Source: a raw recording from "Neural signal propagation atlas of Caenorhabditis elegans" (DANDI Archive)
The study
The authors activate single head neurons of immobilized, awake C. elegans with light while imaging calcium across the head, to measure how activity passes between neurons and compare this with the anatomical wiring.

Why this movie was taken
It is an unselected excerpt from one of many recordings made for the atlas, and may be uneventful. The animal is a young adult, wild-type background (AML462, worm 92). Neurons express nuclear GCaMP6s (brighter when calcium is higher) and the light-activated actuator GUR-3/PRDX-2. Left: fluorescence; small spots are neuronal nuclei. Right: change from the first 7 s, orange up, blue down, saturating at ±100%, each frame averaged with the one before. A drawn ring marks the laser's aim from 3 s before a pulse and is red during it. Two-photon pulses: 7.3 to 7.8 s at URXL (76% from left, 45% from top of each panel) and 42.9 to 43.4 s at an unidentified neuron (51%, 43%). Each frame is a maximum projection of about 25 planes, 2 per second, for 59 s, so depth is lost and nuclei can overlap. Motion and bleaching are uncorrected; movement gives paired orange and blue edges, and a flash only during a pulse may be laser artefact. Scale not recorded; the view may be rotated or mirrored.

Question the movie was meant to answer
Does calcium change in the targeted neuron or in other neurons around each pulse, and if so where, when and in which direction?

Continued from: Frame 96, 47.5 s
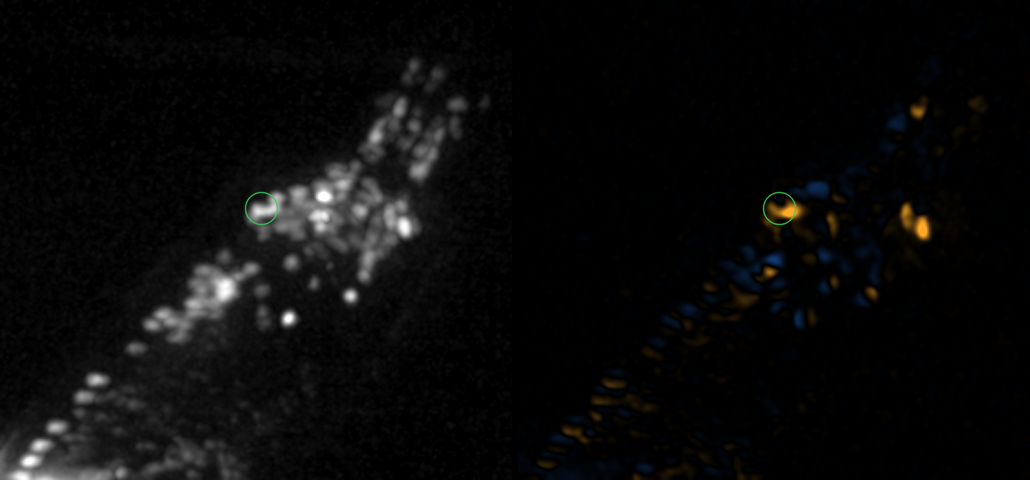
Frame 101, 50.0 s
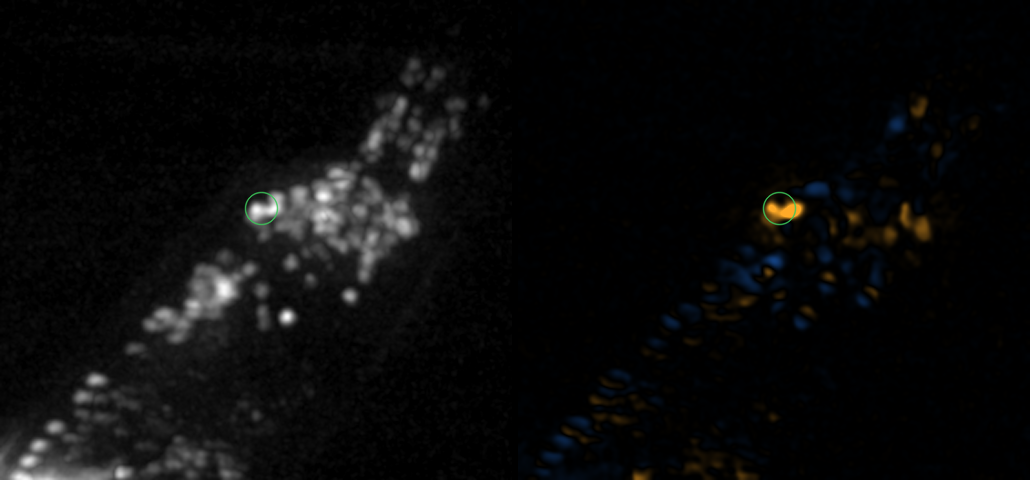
The second target's response is now strong and sustained, and other neurons begin to change. Its signal saturates the change map and extends across the ring by 49.0 s, then holds to 50.0 s, more than 6 s after the laser stopped. Two adjoining lobes brighten in the fluorescence, the one toward the ganglion first, so two neighbouring neurons are probably active, through coupling or shared light exposure.

Across the main ganglion, a compact nucleus beside URXL, steady until now, starts to rise at about 48 s and is some 60% brighter by 50.0 s, with no paired loss and almost no local displacement. It is a plausible distant follower, about 3 s behind the target's first gain. A nucleus in the middle of the ganglion also gains, less clearly because it lies against others that are changing. Over the same interval two mid-ganglion nuclei, one of them the brightest there, begin to dim in place. That could be inhibition or lost drive, though a change in depth is not excluded.

Both lobes at URXL weaken, most noticeably after 48.0 s, while the anterior follower eases further. Continued calcium clearance fits, with movement perhaps exaggerating URXL's step. The target's own glare now obscures the nearest reduced nucleus; the next one is unchanged.

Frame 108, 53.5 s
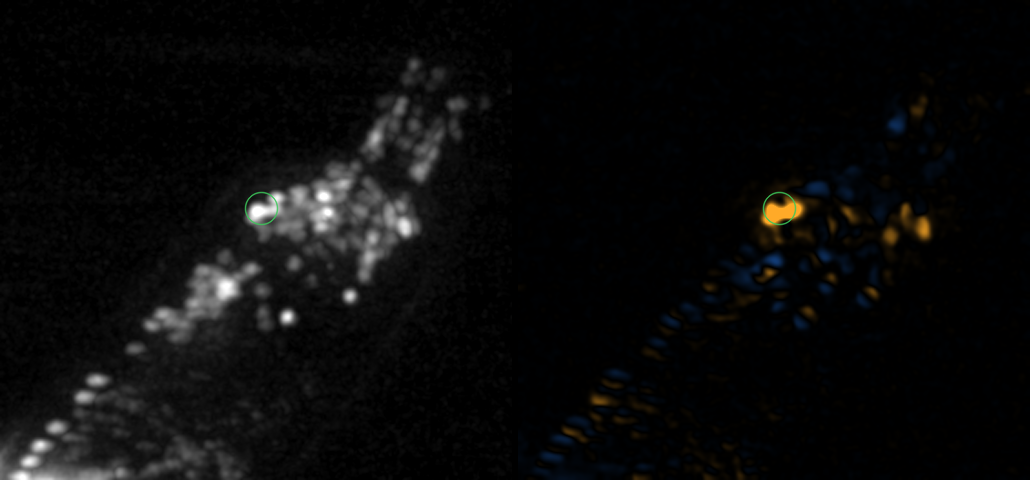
The second target is still building its calcium response about 10 s after the laser stopped, so excitation evidently outlasts the light, as it did at URXL. The lobe farther from the ganglion brightens most and, from about 52.0 s, spreads past the ring's edge, while the inner lobe stays saturated. This keeps two adjoining active neurons likely; the faint surrounding haze is probably their scattered light.

The distant follower beside URXL keeps rising and has nearly doubled its pre-pulse signal by about 53 s, then holds. Its onset after the target's, steady growth and fixed position make a real calcium rise likely, though one trial cannot show that the target drives it. A second nucleus in the middle of the ganglion rises too, but overlaps neighbours and may partly be displacement. Two other mid-ganglion nuclei continue down, one by about a third, while nuclei around them stay steady; reduced activity or inhibition is plausible, with a depth change as the main alternative.

URXL's targeted part continues to fade, and its outer neighbour flickers from frame to frame without a clear trend. The anterior follower is still about a third above its baseline as its calcium clears. The farther of the reduced nuclei beside the target remains low.

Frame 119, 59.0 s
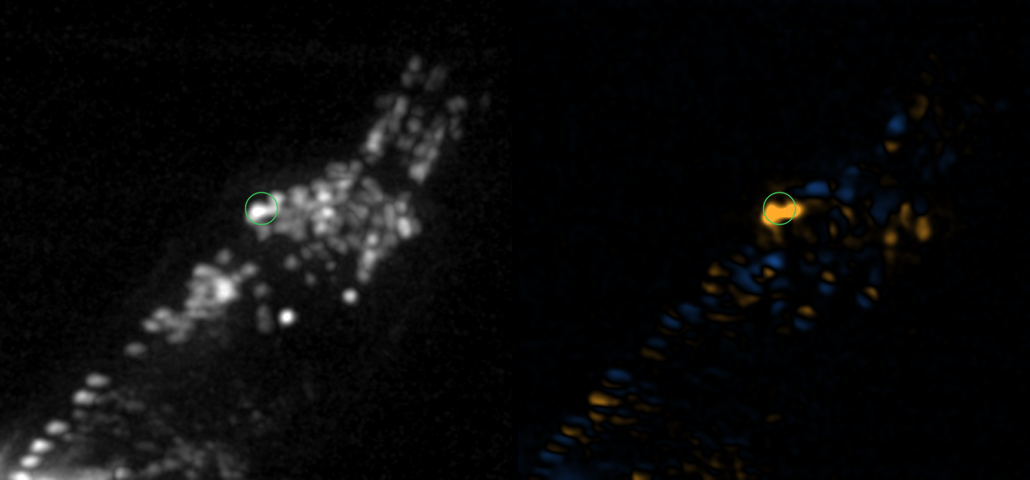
The second target and its adjoining neighbour hold high calcium to the end, more than 15 s after the laser stopped, so their excitation, like URXL's, far outlasts the light. Both lobes stay saturated on the change map throughout, and any plateau or slow decline is hidden there.

The compact nucleus beside URXL also keeps its gain to the end, at about two thirds above its starting level, so it is the best candidate for a follower of the second pulse. Two mid-ganglion nuclei stay dim, one about a third below its level before the pulse and the brightest by at least a fifth. A loss this sustained, with almost no displacement nearby, could be inhibition or withdrawn excitation, but nuclei may also have changed depth. URXL's two lobes go on fading unevenly, as they had been before this pulse.

Both pulses thus preceded delayed, sustained rises at their targets, and each was followed by a rise in a distant neuron: the anterior one, now only slightly above baseline, after URXL's, and the one beside URXL after the second. With one trial of each, causation remains unproven.

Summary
The worm's head neurons influence one another through synapses, gap junctions and neuropeptides, and nuclear GCaMP6s reports their calcium with some delay. Before stimulation most neurons were steady. Brief twitches, probably of pharyngeal or body-wall muscle, displaced the main ganglion and the tissue behind it and reversed within about half a second. URXL flashed during its pulse at 7.3 to 7.8 s, probably from laser light, then fell back. A gain appeared at 9.0 s, grew steadily and doubled the signal by about 12 s, when an adjoining neuron joined. One anterior neuron began rising at 12.5 s, saturated the map by about 18 s and peaked near 23 s. URXL's targeted nucleus declined slowly from about 21 s, and the anterior neuron a few seconds later. The second target also flashed and fell back, then rose from about 45 s, saturated by 49 s and stayed high to 59.0 s. From about 48 s a neuron beside URXL rose and stayed up, while two nuclei in the middle of the ganglion dimmed. GUR-3/PRDX-2 excitation therefore probably outlasts the light, with calcium clearing over tens of seconds.

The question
The movie answers partly. Calcium very probably rose at both targets after their pulses: near baseline at 8.5 s and strong at 21.5 s for URXL, near or slightly below baseline at 44.0 s and strong at 59.0 s for the second target. Each bright area included an adjoining lobe, so I cannot say that only the intended cell responded. One distant neuron rose after each pulse: an anterior one after URXL's (about three times baseline at its peak, weaker at 44.0 s), and one beside URXL after the second (nearly double its pre-pulse level by 53 s and still high at 59.0 s). Both are plausible followers, but one trial of each cannot exclude spontaneous activity. Some nuclei fell. Two near the future second target sank by about two fifths after URXL's pulse, and two in mid-ganglion fell by a fifth to a third after the second. Bleaching is too small to explain this, since most nuclei lost only a few percent, but inhibition is not shown.

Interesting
Both targets rose only after the light ended, becoming visible one to two seconds later and reaching half their gain after three to five. Slow GUR-3/PRDX-2 signalling or nuclear lag could cause this; I am confident of the delay, not of its cause. Repeated pulses of graded strength, with a cytoplasmic calcium sensor and voltage recording, would separate membrane, calcium and nuclear delays.

Each target responded as two lobes, and URXL's rose and decayed separately. Neighbours may be coupled or share the light; I am moderately sure two cells are involved. Unprojected planes would separate them, and aiming at each cell, with gap junction mutants, would test coupling.

The second pulse was followed within about 5 s by a rise in one distant neuron and falls in two others, which is what a mixed excitatory and inhibitory output would give. I am fairly confident of the rise, less so of the falls, since a middle-ganglion nucleus also sank and recovered slowly from before any pulse. Repeated trials with sham pulses, and motion-corrected tracking with a calcium-independent fluorophore, would test both.

